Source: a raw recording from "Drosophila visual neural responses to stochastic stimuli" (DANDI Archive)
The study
The authors imaged neurons of the motion-detection circuit in the optic lobe of living Drosophila viewing visual stimuli. They altered ion channel expression in single cell types to ask how the timing of excitatory and inhibitory inputs sets the speed tuning of the direction-selective T4 and T5 cells.

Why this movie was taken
It is one of a set of Mi1 recordings, from control flies and flies expressing the sodium channel NaChBac in Mi1, made to measure Mi1 response dynamics. This is a female control (Mi1_ArcLD), no manipulation listed. Mi1 neurons, excitatory medulla inputs to T4, carry the voltage indicator ArcLight, which dims slightly on depolarisation. One greyscale fluorescence panel; no structures labelled. The clip covers 59.69 s of a longer session (195 frames, about 0.31 s apart, each averaging 4 raw frames at a stated 13 Hz; the series header says 3 Hz, taken as an error). The stimulus during the clip and the scale are not recorded. Frames appear already motion-corrected, which can leave black margins and jumps; 4 raw frames were shifted back. Fixed contrast, gamma 0.8, 1 px smoothing, 2x enlargement; no bleaching correction. Voltage signals may be too small or too fast to see; stripes or uniform flicker are probably stray stimulus light.

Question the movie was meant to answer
Does Mi1 ArcLight fluorescence change over time during a visual stimulation session, and if so where and how fast? The clip may be uneventful.

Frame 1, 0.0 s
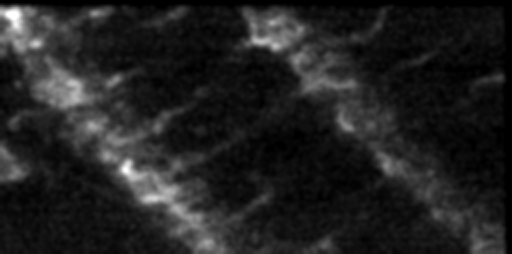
Mi1 neurons carry the brightness-increment (ON) signal through the fly's medulla, and here they are seen as repeated parallel units in a layered neuropil. From other work, each visual column has one Mi1, whose neurite runs across the medulla and branches mainly in layers M1, M5 and M9/10. The lamina neuron L1 releases glutamate, which inhibits Mi1 through chloride channels, so a brightening that quiets L1 lets Mi1 depolarise. Mi1 then passes a largely graded signal, via acetylcholine, to T4 dendrites in M10. How quickly its voltage rises and decays helps set the speeds T4 prefers. This control fly supplies the natural time course against which NaChBac-expressing Mi1 can be compared.

ArcLight sits in the membrane, so it outlines the arbors: two oblique bands of dense, knotted branches are probably two Mi1 layers, and the thin neurites between them are probably the columnar shafts, cut short where they leave the optical plane. Which layer is which cannot be told from this frame. The arbors look intact, and one band is brighter, which may reflect more membrane, more indicator or better focus rather than a different voltage. A single frame gives only a baseline; depolarisation would appear later as slight dimming, perhaps too small or brief to see here.

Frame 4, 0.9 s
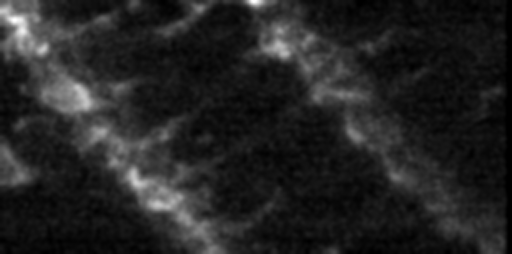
The fly's brain most likely moved slightly, so the microscope now cuts the same Mi1 neurons at a slightly different depth. Both arbor layers shift together and keep their spacing. A sideways jump alone could come from motion correction, but some columnar shafts fade while others become clearer, including one between the layers near the upper edge. Neurites cannot grow or retract this much in under a second, so sections of different Mi1 shafts are probably passing through focus. The rounded arbor also loses its knotted interior and shows a smooth bright edge, as a new slice through the same branches would. Most of this happens after 0.3 s, with blurring at 0.6 s. In a living, restrained fly, muscle contractions or haemolymph pumping are plausible causes.

The brightest knot and parts of the second layer dim, the direction expected for ArcLight on depolarisation, but loss of focus explains this equally well. No voltage response can be claimed here.

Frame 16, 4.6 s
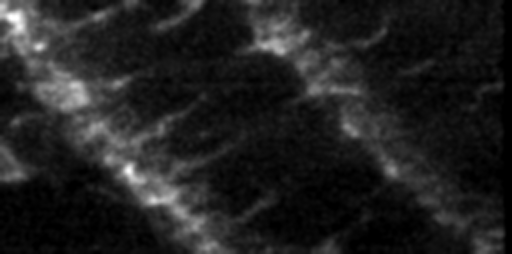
The fly's brain holds a displaced position for about two seconds and then moves back nearly to where it began, so different slices of the same Mi1 arbors pass through focus and no voltage response stands out. Both layers finish shifting by 1.5 s, stay there until 3.7 s and are almost back by 4.6 s. While displaced, a knot in the second layer is compact and bright; by 4.0 s it has widened into a ragged strip, and shafts leaving the first layer can be followed further toward the second by 4.6 s. The rounded arbor regains its grainy interior, which supports the earlier view that its smooth look was a matter of focus. A hold followed by a return would fit a muscle that contracts and then relaxes, though none is visible.

Depolarisation should dim ArcLight without redrawing the branches, but here brightness changes along with shape and position. Mi1 responses in other recordings rise and fall over roughly a hundred milliseconds, so averaging each frame over about 0.3 s would blunt them. Mi1 may well be responding, but this interval cannot show it.

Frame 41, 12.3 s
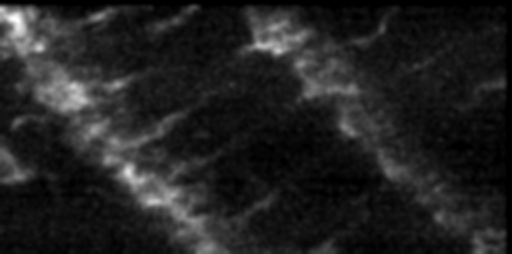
The Mi1 neurons keep the same arbors and nearly the same ArcLight brightness for almost eight seconds, so any voltage change is too small, brief or local to stand out. The brightest knot in the first layer flickers by about 5% between frames without a sustained trend. Parts of the two layers and the dark gaps that were scanned at the same moment brighten together, while parts of the same layer scanned at other moments do not follow. That pattern points to stray light rather than membrane voltage, which has no reason to follow the scan.

The brain has probably settled, with only slight residual drift. The compact spot low in the second layer has already spread by 5.8 s and changes little afterwards. By 12.3 s, one shaft leaving the first layer looks smoother and can be followed further toward the second. This supports the idea that Mi1 neurites link the two layers.

Silence is not implied. Each Mi1 views a different point in space, so a patterned stimulus would probably drive columns at different times. Revealing that would require averaging each column's signal against the stimulus.

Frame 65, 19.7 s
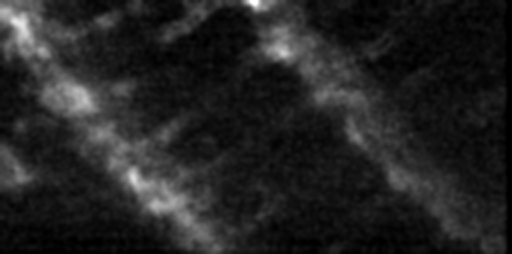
The fly's brain most likely lurches after more than six seconds of near stillness, carrying the Mi1 arbors partly out of the imaging plane. Up to 18.5 s the layers, shafts and rounded arbor hold their shape and ArcLight brightness apart from small flicker, so no sustained voltage change stands out. By 19.7 s both layers have shifted together and look smoother, and most thin shafts have faded or broken up. The second layer loses its lattice of branches, while a bright patch appears at its upper end, probably membrane brought into view from beside or below the earlier section.

Widespread depolarisation could dim Mi1 but could not move its branches or reveal new ones. The shaft beyond the second layer now looks doubled, which could mean movement during frame averaging or a neighbouring neurite in focus. A muscle contraction, such as proboscis extension, is a plausible trigger, though no muscle is visible. Whether the brain returns to its earlier position will show if this was a transient twitch or a lasting shift.

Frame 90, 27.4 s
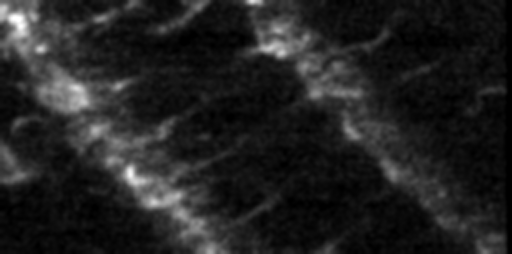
The fly's brain stays displaced for about six seconds and only then slips roughly halfway back, so the displacement is a held position rather than a quick twitch. Mi1 branches regain much of their detail by 20.9 s, and the shaft beyond the second layer is single again, which favours movement during averaging as the cause of its doubling. Sharper branches do not mean a return, since both layers keep their shifted place until 25.8 s. The second layer's compact knot lasts until 24.9 s and opens into a ragged strip by 26.2 s, as the layers move partway back. The same pairing of knot with displacement and strip with return was seen early in the clip. A sustained muscle contraction that partly relaxes is a plausible cause.

Around 23.4 s a neurite can be followed from near the first layer into the second, where it appears to fork. This is the clearest support yet that Mi1 shafts link the layers, although overlapping neurites are possible. It has largely faded by 24.9 s while other shafts sharpen, as expected from changing depth. ArcLight brightness follows these shifts, so no voltage response can be separated out.

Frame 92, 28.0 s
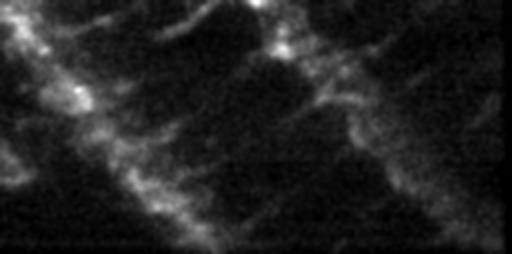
The fly's brain probably jerks again, moving the Mi1 arbors through the imaging plane. There is only a slight shift at 27.7 s, but by 28.0 s the ragged strip in the second layer has tightened into a compact bright knot, reversing the change seen during the slow drift. Compact knots also followed the two earlier jerks before spreading, so the tissue may be displaced quickly and then creep back towards rest. Irregular gaps between jerks favour occasional muscle contractions over steady heart pumping, although neither is visible.

Lower in the second layer, a faint neurite from the first-layer side now meets two branches in a fork, resembling the one near 23.4 s. This strengthens the case that Mi1 shafts arborise there, although overlap remains possible. Meanwhile several shafts between the layers fade and the curved one beyond them breaks up. ArcLight brightens in the knot while nearby neurites dim and change outline, so focus explains this better than voltage.

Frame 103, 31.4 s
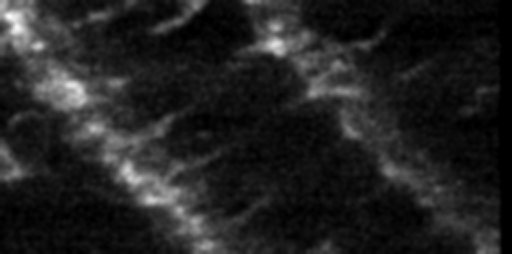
The fly's brain stays out of place for about three seconds and wobbles in depth there before it swings back. Branches are still crisp at 28.6 s, but by 29.5 s both layers look smooth and most thin shafts have faded, while the second layer's knot stays compact and bright. Detail partly returns by 30.2 s and is sharp by 30.8 s, although the layers have hardly moved sideways. The Mi1 arbors were therefore probably carried up or down through the imaging plane. The main return comes next: between 30.8 and 31.4 s the whole field slides almost back to its early resting place, and the knot spreads, as after earlier movements. This return is as quick as the displacement, as if a held contraction had let go.

The fork in the second layer and the thin neurite crossing that layer return with nearly the same shape, so they are stable parts of the arbor going in and out of focus. ArcLight dims where branches blur and recovers as they sharpen, so motion masks any Mi1 voltage response.

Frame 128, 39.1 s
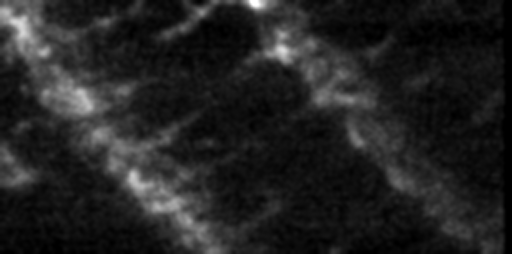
The fly's brain rests for about seven seconds, then most likely lurches again between 38.5 and 39.1 s. During the quiet stretch, Mi1 arbors keep their shape and ArcLight brightness apart from flicker and slow drift. Near 35.1 s two roughly parallel neurites can be followed faintly from the first layer toward the second, one to the ragged strip and one to the forked branches. That fits neighbouring columns, each with an Mi1 shaft linking the layers, although overlap cannot be excluded.

By 39.1 s both layers have moved together, the shafts have faded and the strip has tightened into a knot. A bright patch enters at the second layer's upper end, as at 19.7 s, because the tissue again shifts the same way and by about as much. The brain therefore seems to switch between a resting and a displaced position, as it would if one muscle pulled on it repeatedly. The previous departure from rest came nearly twenty seconds earlier, with a second push near 28 s while the tissue was still displaced, so no regular rhythm is evident. New membrane coming into view explains the brightening better than voltage.

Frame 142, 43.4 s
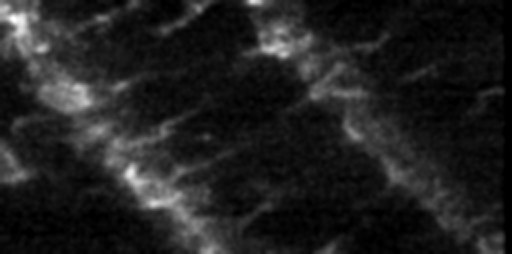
The fly's brain stays out of place for nearly four seconds, wobbling there, and is then about halfway back by 43.4 s, with the Mi1 arbors in a sharper plane. The hold is similar in length to the one after 28 s but shorter than the one that followed 19.7 s, so the displaced position can be kept for different times. A prolonged or repeated muscle contraction is a plausible cause. The second layer's knot is compact and bright at 40.6 and 41.8 s but blunter at 41.2 s, then opens into a grainy cluster by 42.8 s. Hyperpolarisation could brighten ArcLight, but it would not reshape the knot or blur branches across both layers, so changing focus is the better explanation.

By 43.4 s the fork in the second layer is crisp, with a faint neurite reaching it from the first-layer side, and several shafts have sharpened together. The fork's return after another displacement supports it being a stable Mi1 branch point, though overlapping neurites remain possible. No separate voltage response can be identified.

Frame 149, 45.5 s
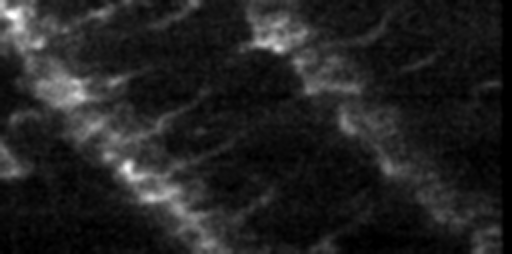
The fly's brain completes its return, pausing partway before the Mi1 arbors reach their resting place. Both layers hold about halfway from 43.4 to 44.3 s, slip slightly outward at 44.6 s and then move back between 44.9 and 45.5 s. The brief softness at 44.9 s is probably this movement blurred during averaging, since the branches are sharp again at 45.2 s. The stepwise return, like the one before 27.4 s, suggests that whatever displaces the brain relaxes in stages.

The fork in the second layer changes most. Its oblique arm is clear at 43.4 s, weakens at 43.7 s and is largely lost by 44.0 s, giving way to a fine mesh of branches, while its other arm persists. The neurite arriving from the first-layer side stays faint but does not fade with it, so the two need not lie at the same depth. The neurite may feed the arm that persists, feed both, or simply pass over them. Local loss of ArcLight signal might suggest depolarisation, but here it comes with altered branch shapes and a moving brain, so no voltage response can be claimed.

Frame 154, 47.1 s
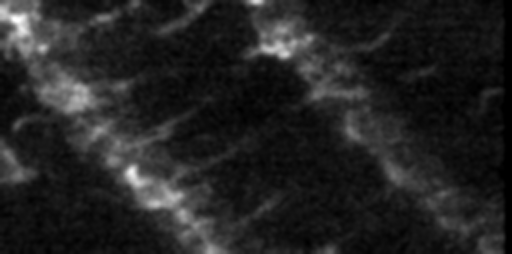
The fly's brain sits at its resting place for more than a second, then moves about half as far as in the earlier lurches, carrying both Mi1 layers together. Both layers and the shafts soften at 45.8 s with almost no net shift and are crisp again by 46.5 s, which suggests a small twitch or a brief change of depth. By 47.1 s the field has moved sideways, and a bright edge enters at the second layer's upper end. The strip there stays open instead of tightening into the compact knot seen at 19.7 and 39.1 s. This may be a weaker pull on the brain or the first part of a larger one; one shifted frame cannot tell.

The new plane also reveals Mi1 anatomy: a shaft leaving the first layer, just beyond its brightest knot, can now be followed faintly almost to the second layer. This resembles the path near 35.1 s and strengthens the case that Mi1 shafts link the layers. ArcLight in the brightest first-layer knot shows no sustained change, so no voltage response stands out.

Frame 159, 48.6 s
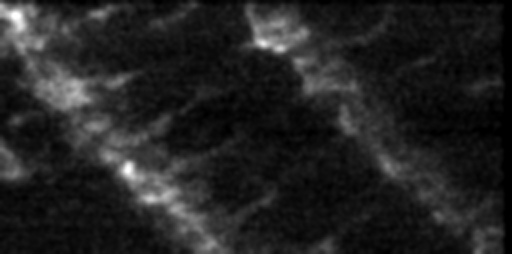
The fly's brain slides back to its resting place over about a second and a half, so the movement at 47.1 s was a small, brief displacement. Both layers creep together in the direction opposite to that shift and are back by 48.6 s, while the second layer's strip keeps its bright lower rim. The return is slower than the push, as a tissue settling after a weak pull might be. The shaft near the upper edge between the layers fades, whereas a short neurite leaving the first layer brightens by 47.4 s and stays clear. Such opposite changes fit differing depths better than a shared voltage signal.

The fork's oblique arm partly returns by 47.7 s, with a faint neurite reaching the fork from the first-layer side at 47.4 s, and then weakens while the other arm persists. The arm is most visible away from the resting plane, which suggests it lies at a slightly different depth from the rest of the fork. The first layer's brightest knot shows no sustained ArcLight change, so no voltage response stands out.

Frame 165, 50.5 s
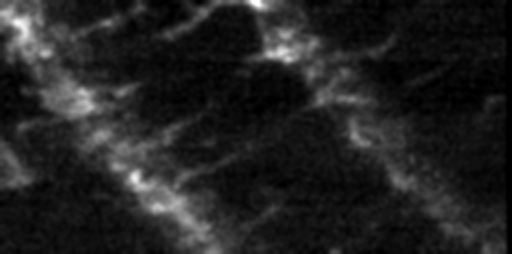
The fly's brain rests for just over a second, then most likely lurches to its displaced position within about half a second. From 48.6 to 49.8 s both layers stay where they were during the long quiet stretches, and branches are clear from 48.9 s. Both layers blur at 50.2 s as they start to move, as movement during frame averaging would do. By 50.5 s they have shifted together by as much as in the earlier large lurches and sharpened again, and bright membrane reappears at the second layer's upper end. Sharp branches so soon after the move suggest that the tissue is briefly held still there.

A thin shaft can now be followed from the first layer, just beyond its brightest knot, faintly to the base of the second layer's fork, whose oblique arm has also returned. This reappearance strengthens the case for one Mi1 process crossing between layers and branching there, although overlap remains possible. The ArcLight changes follow movement, leaving no separable voltage response.

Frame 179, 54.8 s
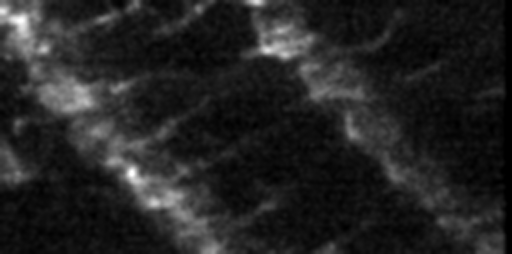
The fly's brain stays displaced for nearly four seconds, changing focus as it does so, and is then about halfway back by 54.8 s. Both layers soften by 51.1 s, partly recover at 52.0 s and blur again at 52.6 s, when the second layer's knot is compact and bright, yet their sideways position hardly changes. The Mi1 arbors are therefore probably rocking in depth while held to one side. Branches are crisp again at 54.2 s before the tissue has moved back. The return starts at 54.5 s, and by 54.8 s the knot has opened into a ragged strip.

The fork's oblique arm and the shaft reaching its base are clear together at 54.2 s, then weaken as a mesh replaces the open fork. A similar loss of the oblique arm came with the previous large return, so its visibility seems tied to the tissue's position. Another neurite can now be followed faintly from the first layer to the strip, as near 35.1 s, fitting neighbouring columns with parallel shafts.

ArcLight in the knot peaks when the tissue is displaced, so movement explains the change better than voltage.

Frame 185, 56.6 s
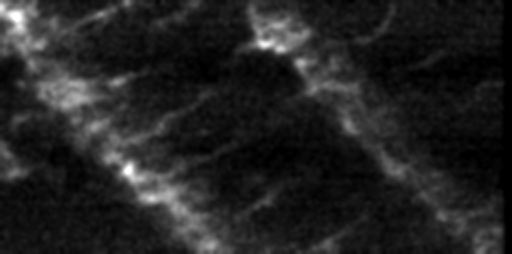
The fly's brain finishes its return, creeping from about halfway back to its resting place by 56.6 s and carrying both Mi1 layers together. It pauses until 55.7 s and then slides the rest of the way, while the branches stay crisp. This slow ending resembles the stepwise return after the lurch near 39 s and differs from the swift one near 31 s. The second layer's strip regains a bright lower rim as it arrives, as in other resting views.

A faint neurite reaches the base of the second layer's fork near 55.7 s, while the crosswise arm is clear and the oblique arm is still lost in mesh. This again suggests that the neurite does not depend on the depth at which the oblique arm is seen; it may feed both arms or simply overlap them. Brightness changes in the first layer's brightest knot are no larger than frame-to-frame flicker, so no voltage response stands out.

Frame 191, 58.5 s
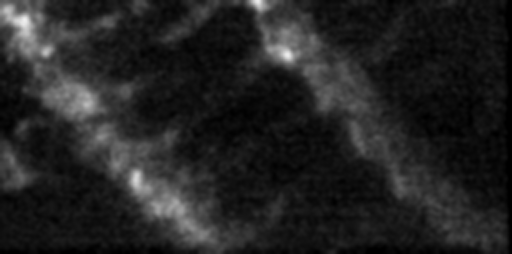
The fly's brain most likely lurches again, carrying the Mi1 arbors out of their resting plane after about a second and a half at rest. Up to 57.8 s the branches stay crisp, and near 57.2 s two roughly parallel shafts extend from the first layer toward the second, as expected for neighbouring columns. A slight shift at 58.2 s precedes the main movement. By 58.5 s both layers have moved together as far as in earlier lurches, most shafts have faded, and the second layer's strip and crosswise arm have given way to a compact knot and smooth haze. Bright membrane enters at that layer's upper end, as before.

This comes about eight seconds after the lurch near 50.2 s, whereas the two before it were about eleven seconds apart. Departures from rest are thus uneven, which fits occasional muscle contractions better than a steady pump. Depolarisation could dim ArcLight, but not relocate the arbors, and the quiet stretch shows no sustained voltage change.

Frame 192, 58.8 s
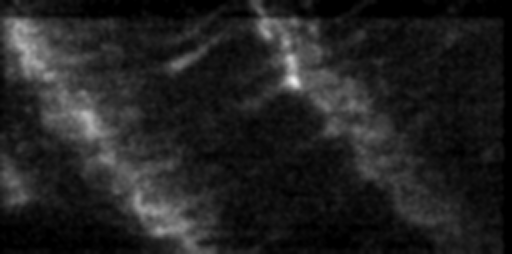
The fly's brain probably remains displaced in the lurch that began near 58.2 s, with the Mi1 arbors cut in yet another plane. Both layers appear to jump much further than before, but about half of that jump is as deep as the blank margin left by motion correction. The tissue itself has therefore probably moved no further than in earlier lurches. Correction cannot explain the new branch shapes, which differ more from the resting view than at any earlier time. The second layer's knot becomes the bright end of a thin process running along the layer, and a faint neurite now leaves it toward the first layer. A short shaft between the layers also sharpens. These fit Mi1 processes coming into focus, and the faint neurite adds modest support for shafts linking the layers.

The first layer's brightest knot dims by about a fifth in one frame, as depolarisation would make ArcLight do, but its outline changes too. Movement and focus explain this better than voltage, and recovery is not yet visible.

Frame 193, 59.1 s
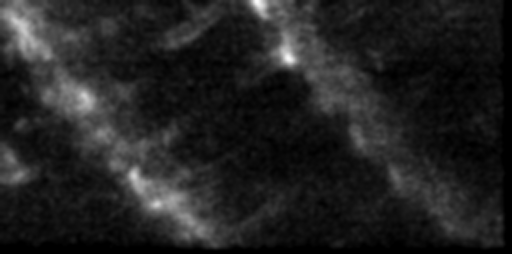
The fly's brain most likely stays displaced in the same lurch, so the Mi1 arbors are cut in another plane and have not come to rest. Both layers reappear where they were at 58.5 s, so much of the jump at 58.8 s and of this apparent swing back probably comes from motion correction. The change of depth is more trustworthy: the second layer's thin process shortens to a compact knot beside smooth haze, much as at 58.5 s, and the faint neurite leaving it weakens. The short shaft between the layers now looks broader and doubled, as movement during averaging or a second neurite in focus could produce.

Toward the lower end of the first layer, the branches tighten into two bright spots, and a faint curved shaft emerges beside them toward the second layer. Hyperpolarisation could brighten ArcLight, but these branches change shape while the second layer's process fades, so changing depth explains this better than voltage.

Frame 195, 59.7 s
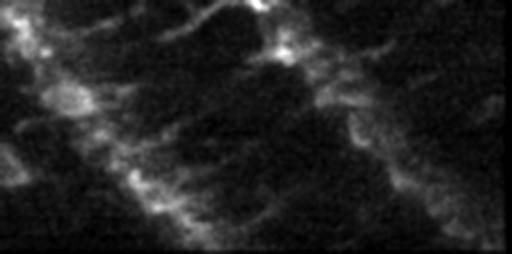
The fly's brain stays displaced while the Mi1 arbors come back into a sharp plane about a second after the lurch began. Most of the recovery comes by 59.4 s, when the second layer's haze resolves into its fork, and branches are clearer still by 59.7 s. Both layers remain as far from their resting place as in earlier held displacements, and bright membrane remains at the second layer's upper end. The tissue has thus probably steadied in its displaced position, as at 50.5 s, without returning.

The short shaft between the layers is single again, which favours movement during averaging as the cause of its doubling. At 59.4 s a faint neurite runs from the first layer towards the fork's base while the oblique arm is clear, and both are still visible at 59.7 s. This again suggests one Mi1 process linking the layers, without excluding overlap.

ArcLight changes follow the returning branch shapes. The clip therefore ends with movement as its dominant signal and no separable Mi1 voltage response, which does not mean that Mi1 was silent.

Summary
Mi1 neurons receive L1's sign-inverted luminance signal and pass a graded ON signal to T4. Their voltage dynamics help set T4's speed tuning, as known from other work. Here ArcLight outlines two Mi1 arbor layers joined by thin columnar shafts. The arbors kept their architecture for the whole minute, but the living brain around them switched between a resting and a displaced position. It was displaced at about 0.6–4 s, 19–31 s (partly recovering near 26–27.5 s, then pushed out again at 28 s), 39–45 s, 50–56 s and from 58.5 s to the end, with a brief half-sized shift at 47.1 s. Each large displacement took the same direction and about the same distance, moved both layers together and changed the depth in focus. Returns were swift or stepwise. A muscle that contracts, holds and relaxes is a plausible cause, though none was visible. Two other control flies' recordings showed almost no such movement. No depolarisation could be separated from it.

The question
Partly. Mi1 ArcLight fluorescence does change, within one frame (about 0.3 s) to several seconds, most visibly in the second layer's knot and fork and in the shafts. Those changes accompany altered branch shapes and displacement, so focus and motion explain them best. In still stretches (about 5–19 and 32–38.5 s), small arbor regions flickered by roughly 4–7% and the layers as a whole by about 2%. Parts scanned at the same moment, including dark gaps, flickered together, whereas other parts of the same layer did not, which points to stray light. From 5 to 19 s no dimming of both layers lasting about a second was found; one of 5% would have been caught, and one of 3% about three times in four. The brightest first-layer knot and the second-layer knot were about 12% and 16% brighter near 57 s than at 5–19 s, but the rounded arbor was unchanged, so slow focus drift is likely. The movie therefore does not reveal where or how fast Mi1 voltage responds. Smaller, faster or single-column responses remain possible.

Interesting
1. The brain repeatedly went to one displaced position and held it for about two to twelve seconds. Departures from rest came about 19, 20, 11 and 8 s apart, so no rhythm is evident. In other work, flies have muscles that shift the retina and attach to a ridge surrounding it and part of the optic lobes [PMC10103069], and the proboscis is sometimes glued to limit head motion from muscle contractions [PMC8846588]. Either could act here. Filming the retina and proboscis during imaging would test this.

2. A shaft can be followed from the first layer to the base of the second layer's fork when still frames are averaged, which makes a link between layers likely. The fork's oblique arm was much clearer in the displaced plane, while the neurite was present in both. The arm may belong to the same Mi1 or to a neighbour. Sparse labelling and a z-stack would decide.

3. Neurites continue beyond the second layer, and looped, irregular processes lie outside the first, as they do beyond the outer arbor band in other control recordings. If these are cell bodies and their fibres, the first layer is M1 and the second M5, with shafts running on to M9/10. Confidence is low to moderate. A wider field with a medulla layer marker would decide.

